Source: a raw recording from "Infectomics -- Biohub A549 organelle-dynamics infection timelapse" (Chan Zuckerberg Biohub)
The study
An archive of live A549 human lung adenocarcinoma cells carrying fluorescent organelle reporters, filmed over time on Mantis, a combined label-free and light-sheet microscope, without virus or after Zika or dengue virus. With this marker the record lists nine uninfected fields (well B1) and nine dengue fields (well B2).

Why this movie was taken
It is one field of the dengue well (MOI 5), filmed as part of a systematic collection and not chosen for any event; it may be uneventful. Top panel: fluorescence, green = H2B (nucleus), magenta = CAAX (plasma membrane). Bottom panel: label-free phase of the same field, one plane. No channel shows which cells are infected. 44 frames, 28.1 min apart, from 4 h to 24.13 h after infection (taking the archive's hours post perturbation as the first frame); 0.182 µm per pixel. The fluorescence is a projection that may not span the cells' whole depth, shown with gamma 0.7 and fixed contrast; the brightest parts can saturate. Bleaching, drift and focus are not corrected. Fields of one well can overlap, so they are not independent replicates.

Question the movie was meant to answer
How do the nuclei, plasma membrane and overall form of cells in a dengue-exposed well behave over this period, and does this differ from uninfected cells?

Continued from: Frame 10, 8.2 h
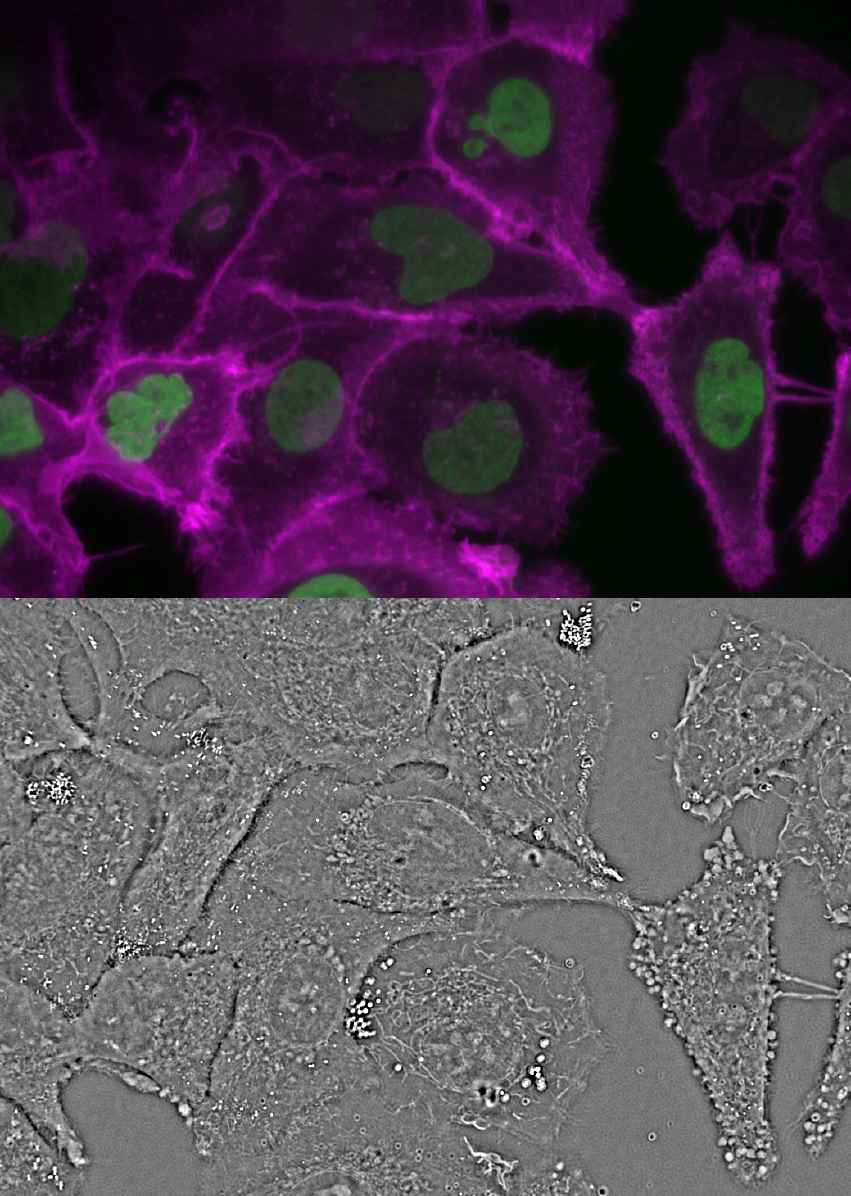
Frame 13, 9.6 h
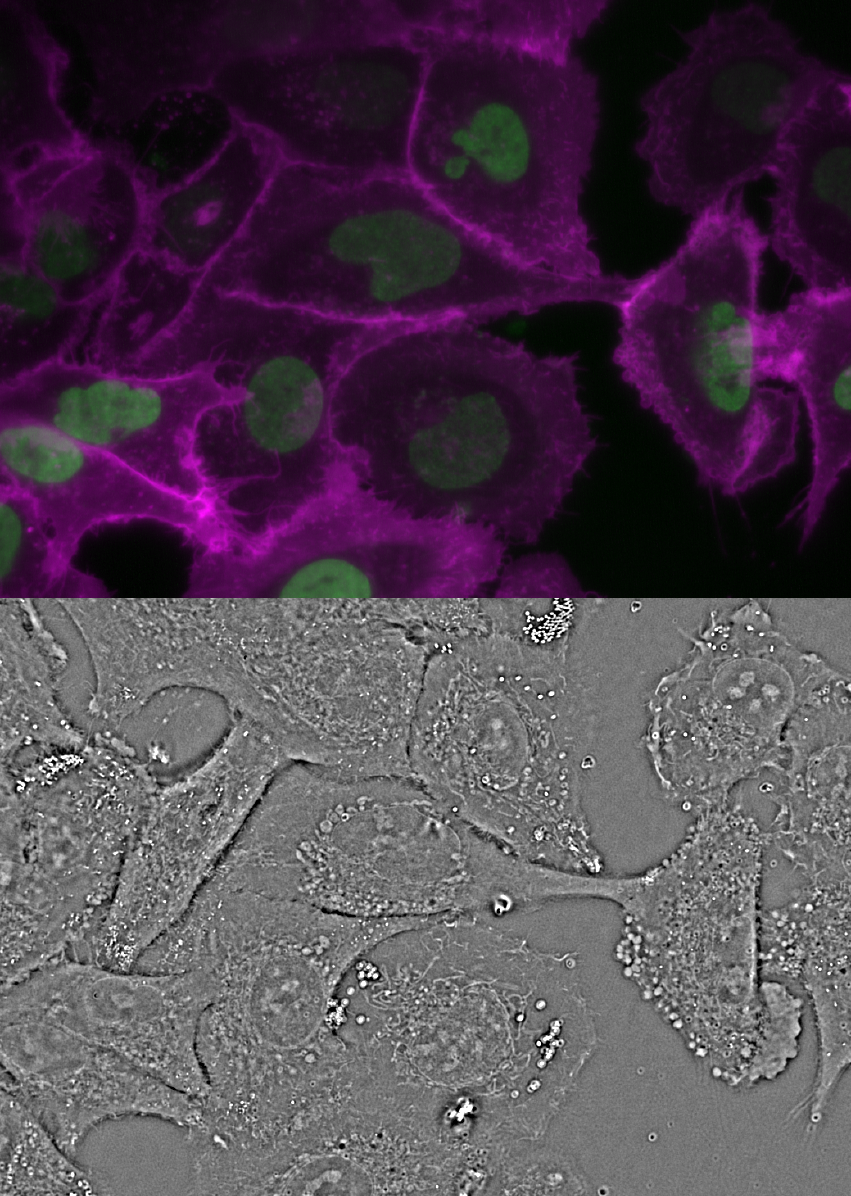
At the left, a cell has probably divided. Its large interphase nucleus at 8.2 h gives way by 8.7 h to irregular, clumped chromatin in a rounded cell, as in early mitosis. Two smaller nuclei lie there by 9.1 h and persist at 9.6 h. The intervening stages fall between frames, so this is inferred, but it suggests that exposure to virus did not stop this cell cycling; its infection status is unknown.

The blebbing cell withdraws its long tip by 8.7 h, leaving retraction fibres, and is briefly almost smooth. Blebs return by 9.1 h, and by 9.6 h it also spreads a thin, ruffled lamella beside the old tip. Blebbing and probable actin-driven protrusion therefore coexist in one cell. Its neighbour advances a blebbed lobe, retracts on stretched threads, then returns to touch or overlap it.

The budded cell's edge has withdrawn from the elongated cell's arm, which now holds the contact alone.

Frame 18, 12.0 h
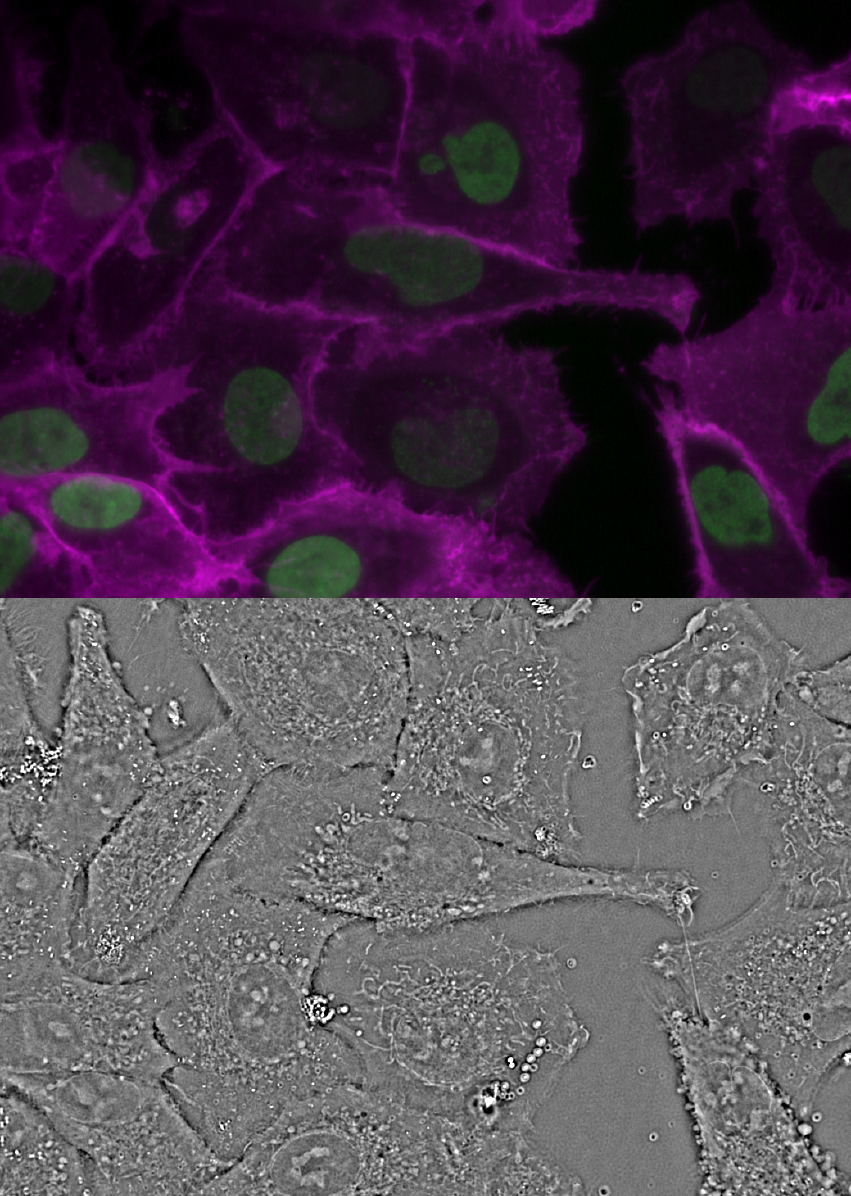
The blebbing cell has now migrated away from the elongated cell and held that direction for over two hours, unlike its earlier reversals; between 9.6 and 11.5 h its nucleus travels about 25 µm. At 10.1 h its front is a cluster of ring-like blebs. By 10.6 h its rear is pulling off, leaving fans of CAAX retraction fibres, and by 12.0 h only a thin tether remains. Phase still shows blebs along its margins, yet the nucleus stays lobed but whole and uncondensed. Sustained movement argues further against apoptosis.

The elongated cell's arm has therefore lost its hold on this partner. It did not recoil: it thickened and its tip reached further into the gap, so it is probably anchored to the substrate. The neighbour sends blebbed lobes into the vacated space at 10.6 and 11.5 h, then occupies it by 12.0 h with a smoother, broad sheet.

At the left, the presumed daughters' nuclei stay in interphase and move apart as one cell draws out a tapered process, supporting the inferred division. Infection remains unassigned.

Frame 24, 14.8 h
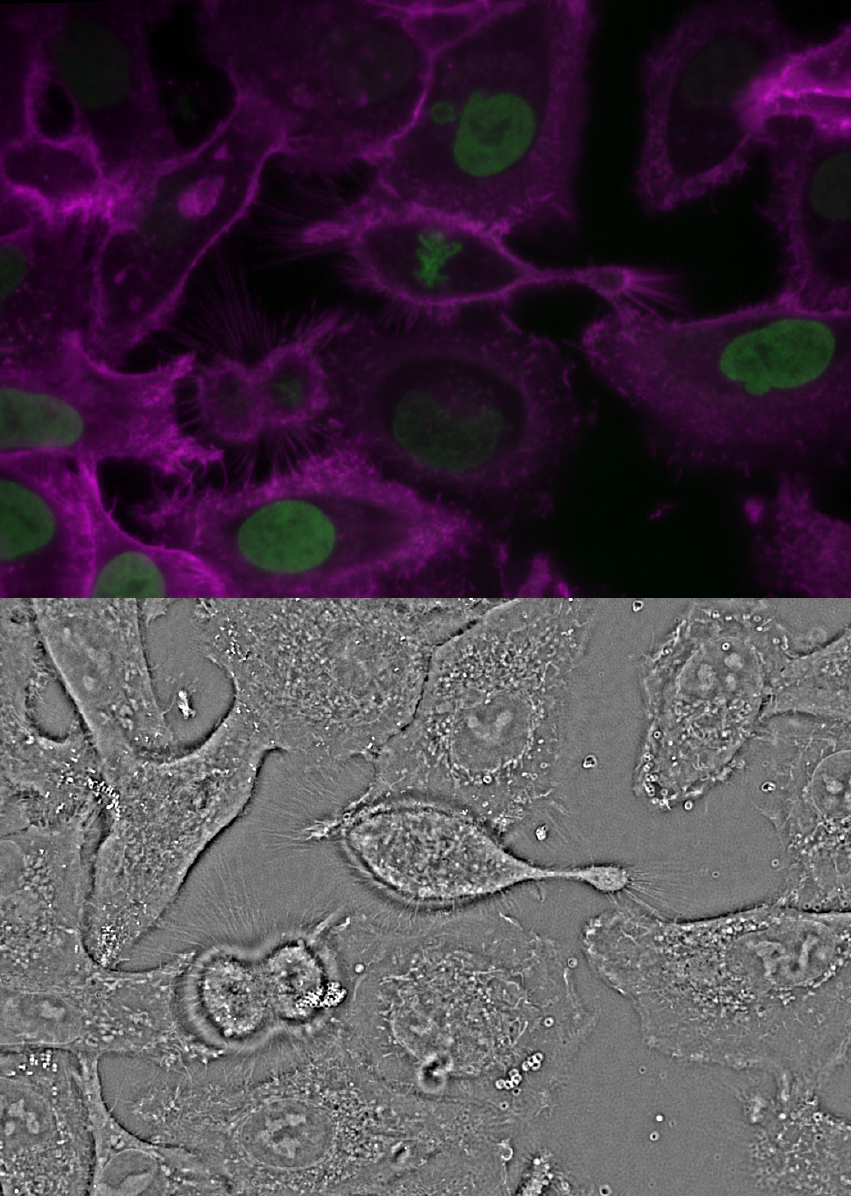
Two cells have entered mitosis. The cell below the elongated one still has a whole, uncondensed nucleus at 13.8 h. By 14.3 h its chromatin is clumped, probably in prometaphase, while its body is still largely flat with edges drawing inward. By 14.8 h it is rounded and cleaving: the furrow, normally made by an actomyosin ring, separates two lobes, and radiating CAAX retraction fibres mark its former footprint. Chromatin is clear in only one lobe, probably because the rounded cell exceeds the sampled depth.

The elongated cell follows by 14.8 h. Its notched nucleus is replaced by irregular condensed chromatin, and its body contracts to a spindle, leaving a thin stalk with a bulbous tip. The textured chromatin favours prometaphase over apoptosis, but its outcome is unseen.

The blebbing cell becomes smoother by 12.9 h and moves on until its nucleus has left the field and only its rear edge remains by 14.8 h; its neighbour advances as a blebbed lobe, then flattens into the gap. Dengue exposure has not stopped division here, though infection remains unassigned.

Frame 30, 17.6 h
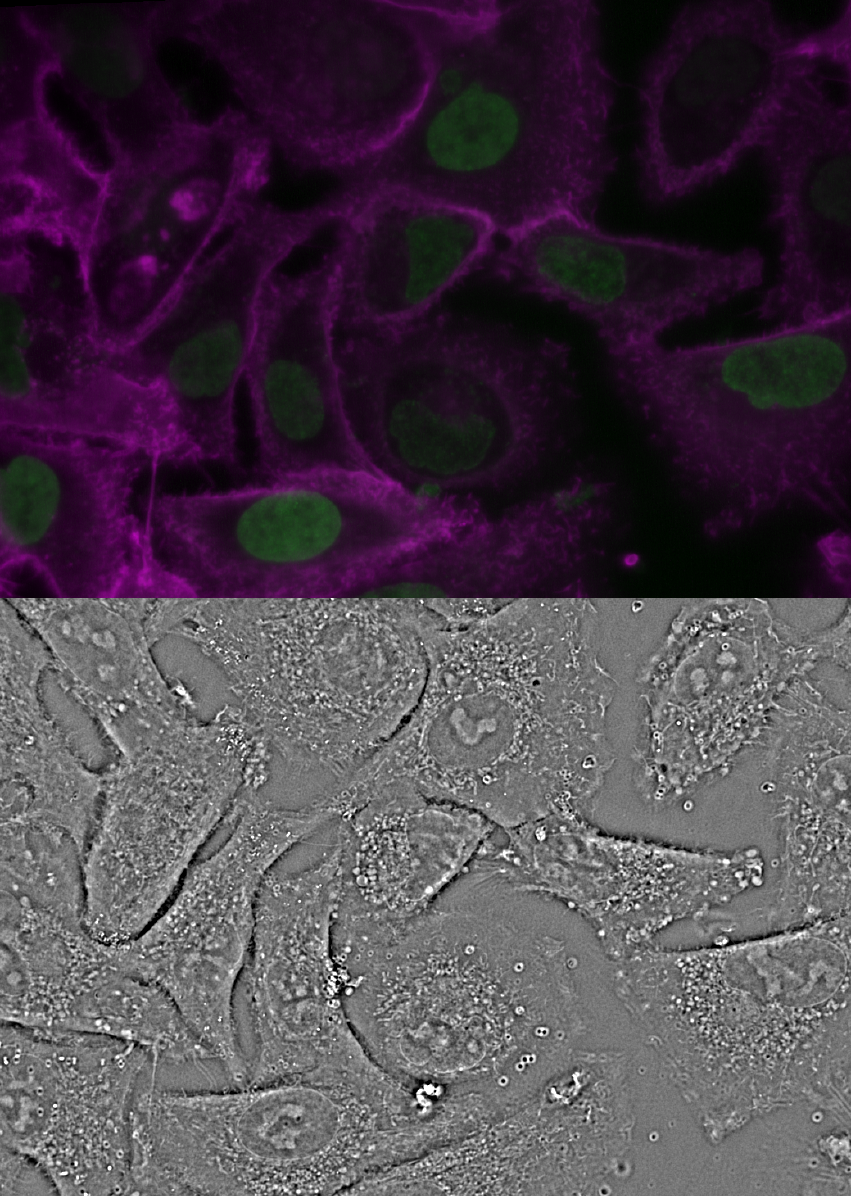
Both mitoses have gone through, so these two cells could still segregate chromatin and cleave more than 14 h into dengue exposure. By 15.2 h the lower cell's daughters each hold a whole, decondensing nucleus and are already flattening. This supports the view that the missing chromatin at 14.8 h was a depth effect. The elongated cell has cleaved into two rounded daughters by then, their chromatin still compact, which confirms prometaphase over apoptosis.

By 15.7 h its daughters have decondensed chromatin and are spreading, probably as mitotic cortical tension falls and adhesions rebuild. One inherits the stalk and broadens along it, so the retained protrusion probably gave it an adhesive track. At 16.2 to 16.6 h a taut, refractile bridge with a central bulge joins the daughters: the intercellular bridge and its midbody, left where the furrow closed on the spindle midzone. The bulge is still between them at 17.6 h, so final abscission may be incomplete, although a remnant can outlast it. The other daughter's nucleus becomes wedge-shaped beside a granule-rich region, perhaps moulded by packed organelles.

The lower pair lengthens more slowly, closing much of the gap above while a slit opens between the sisters. Without an infection marker, normal division does not show whether these cells are infected.

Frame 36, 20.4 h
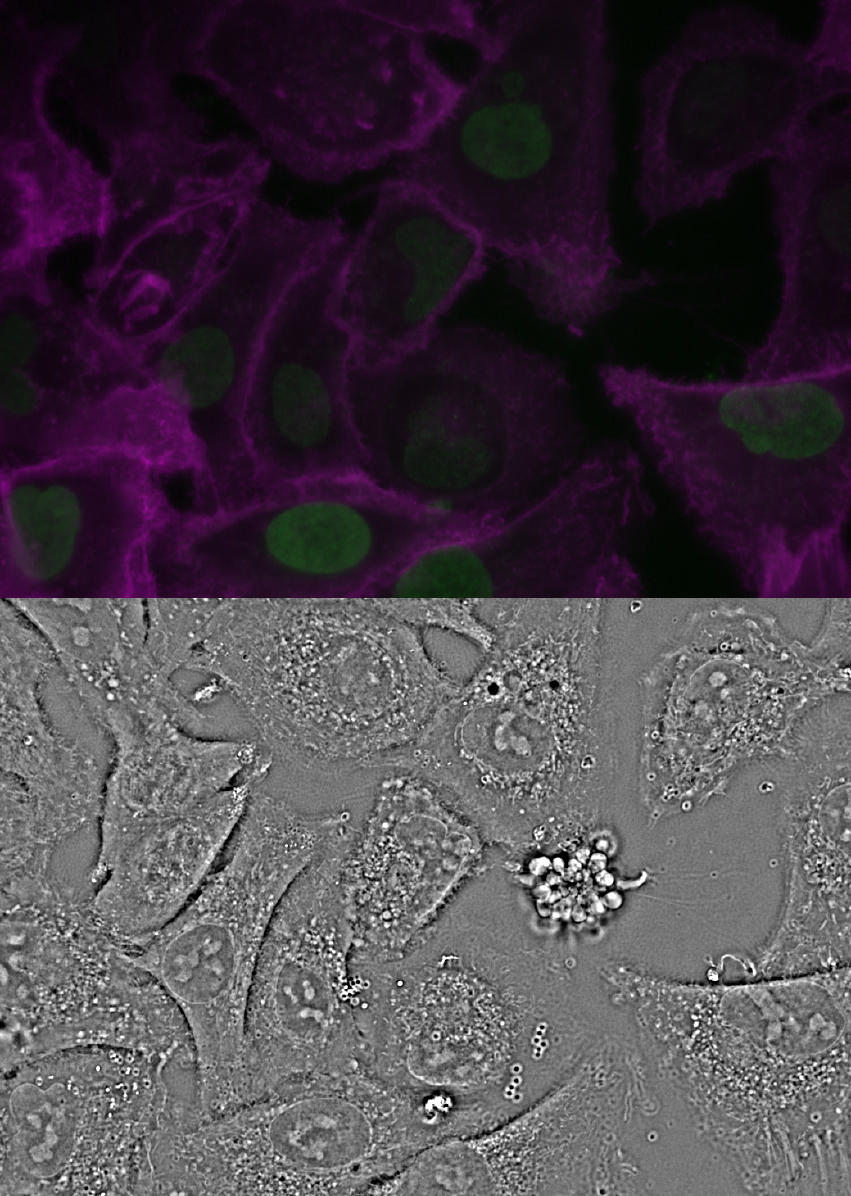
One daughter of the elongated cell, the one that inherited the stalk, has probably died by apoptosis about 5 h after cytokinesis. At 19.9 h it is still spread, with a whole nucleus; by 20.4 h it has collapsed into a cluster of refractile lobes, leaving thin fibres across its former footprint. In apoptosis, caspase-activated ROCK1 drives such forceful contraction and blebbing (PMC8087448), unlike the earlier cell that blebbed while migrating. Only faint H2B specks remain in place of its nucleus, perhaps because the rounded remnant lies outside the sampled depth, so chromatin fragmentation cannot yet be judged and other lytic death remains possible. Its sister stays attached but crowded with blebs along its margin from about 18 h, its nucleus increasingly notched. The midbody-like bulge still lies between them at 19.9 h, so a slow or failed abscission joins virus, chromosome error and light stress as a possible cause.

Division continues elsewhere: a dim-H2B cell at the left, which had carried bright internal CAAX bodies, rounds by 18.5 h on radiating retraction fibres, is two cells by 19.0 h, then flattens with CAAX-rich folds and a new body beside one nucleus. The slit between the lower sisters has closed, so that separation was temporary.

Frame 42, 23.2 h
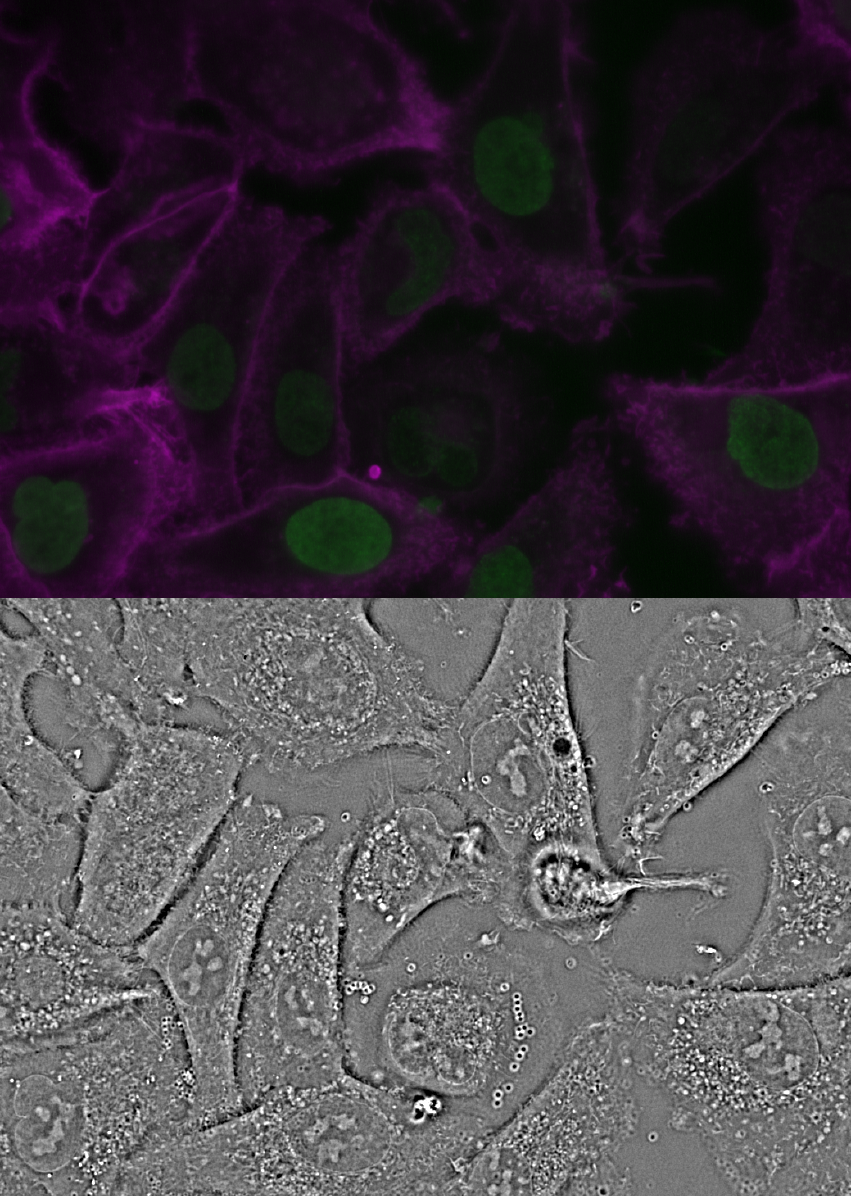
The collapsed daughter has not re-spread in almost three hours and its chromatin has broken up, which strengthens the case for apoptosis. Several separate H2B-positive spheres appear in the remnant from 20.9 to 21.8 h; the largest, about 4 µm wide, lies at a lobe at 21.8 h and persists at 23.2 h. Other refractile debris gives faint signal in this channel, so the H2B reading is not absolute. The lobes stay numerous until 21.3 h, give way to fewer, larger ones, and by 22.3 h to a compact body that grows long, stiff-looking processes, perhaps the drawn-out protrusions of late apoptosis. One process runs toward its sister, where the midbody lay. The budded cell draws its edge to the remnant and spreads a ruffled sheet around or beneath it; uptake is possible but not shown. Two dark inclusions were already in that cell at 20.4 h, over 30 µm from the remnant, so they are unlikely to be swallowed debris; one enlarges to about 3 µm.

The sister loses its blebs, while its nucleus stays curved around granules. In the flat cell nearby, the dim nucleus narrows into two lobes amid dense perinuclear granules, perhaps through organelle crowding.

A lower cell rounds by 21.8 h, then spreads with a smaller nucleus by 22.7 h, so it probably divided at the field's edge. The left daughters close their gap as their CAAX-rich folds shrink, while the body beside the nucleus remains. Infection remains unassigned.

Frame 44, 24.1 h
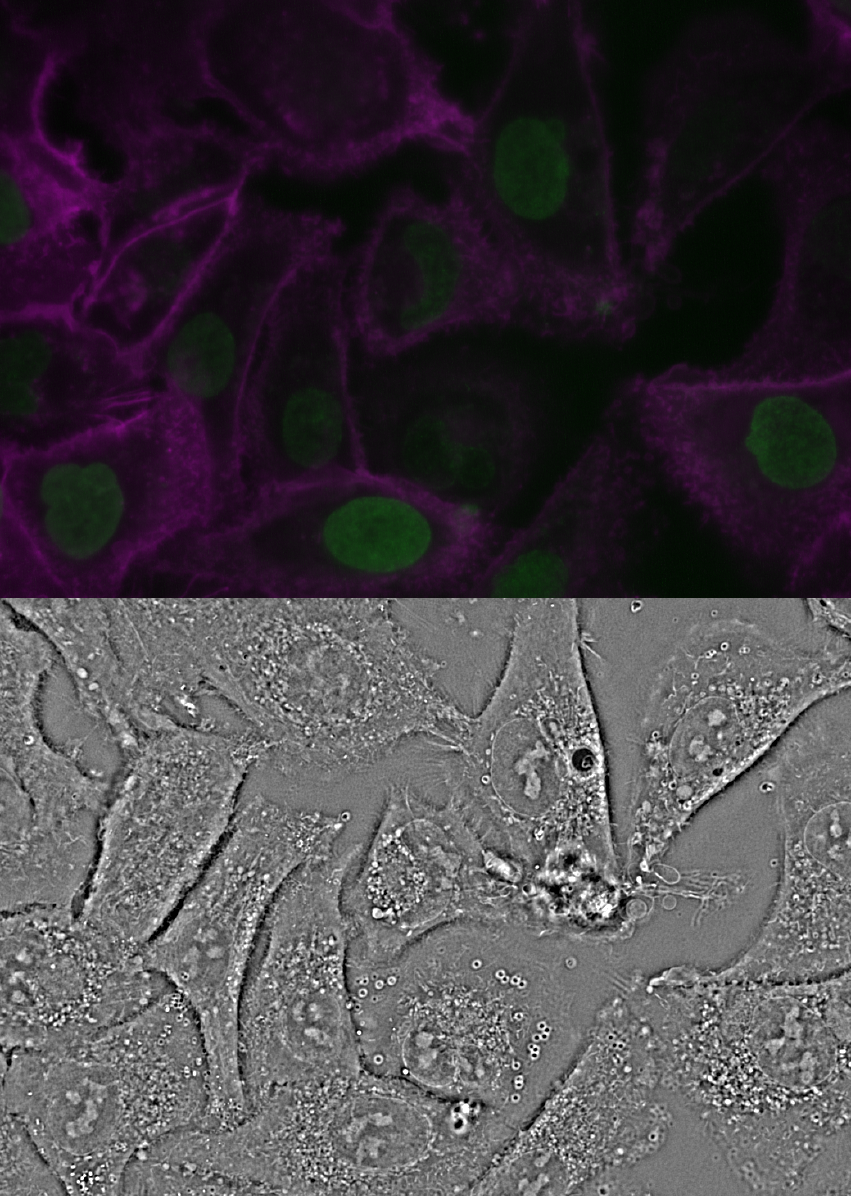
The dead daughter is now breaking down rather than contracting. Its compact body loosens by 24.1 h into an irregular, refractile mass, and its long process frays into thin strands beside pale, balloon-like vesicles, probably as cortex and membrane lose integrity (secondary necrosis is possible). The largest H2B sphere, still about 3.5 µm wide, stays within the remnant, as expected for an apoptotic chromatin fragment. The remnant stays against the budded cell, whose dark inclusion has swollen to nearly 4 µm at 23.7 h and then becomes a ring-like body. Because it has enlarged steadily since before this contact, a vacuole or droplet is likelier than engulfed material. That cell's nucleus still has its small, dim, ring-like micronucleus at its edge.

The sister draws in its tapered tail but keeps its crescent nucleus around granules. At the left, CAAX-rich folds reduce to a few parallel lines and the body beside a nucleus as neighbours settle together, continuing their spreading.

By 24 h most cells remain attached with uncondensed nuclei, despite one likely death and several divisions. No widespread cytopathic change is evident, and without an infection marker nothing here can be attributed to dengue.

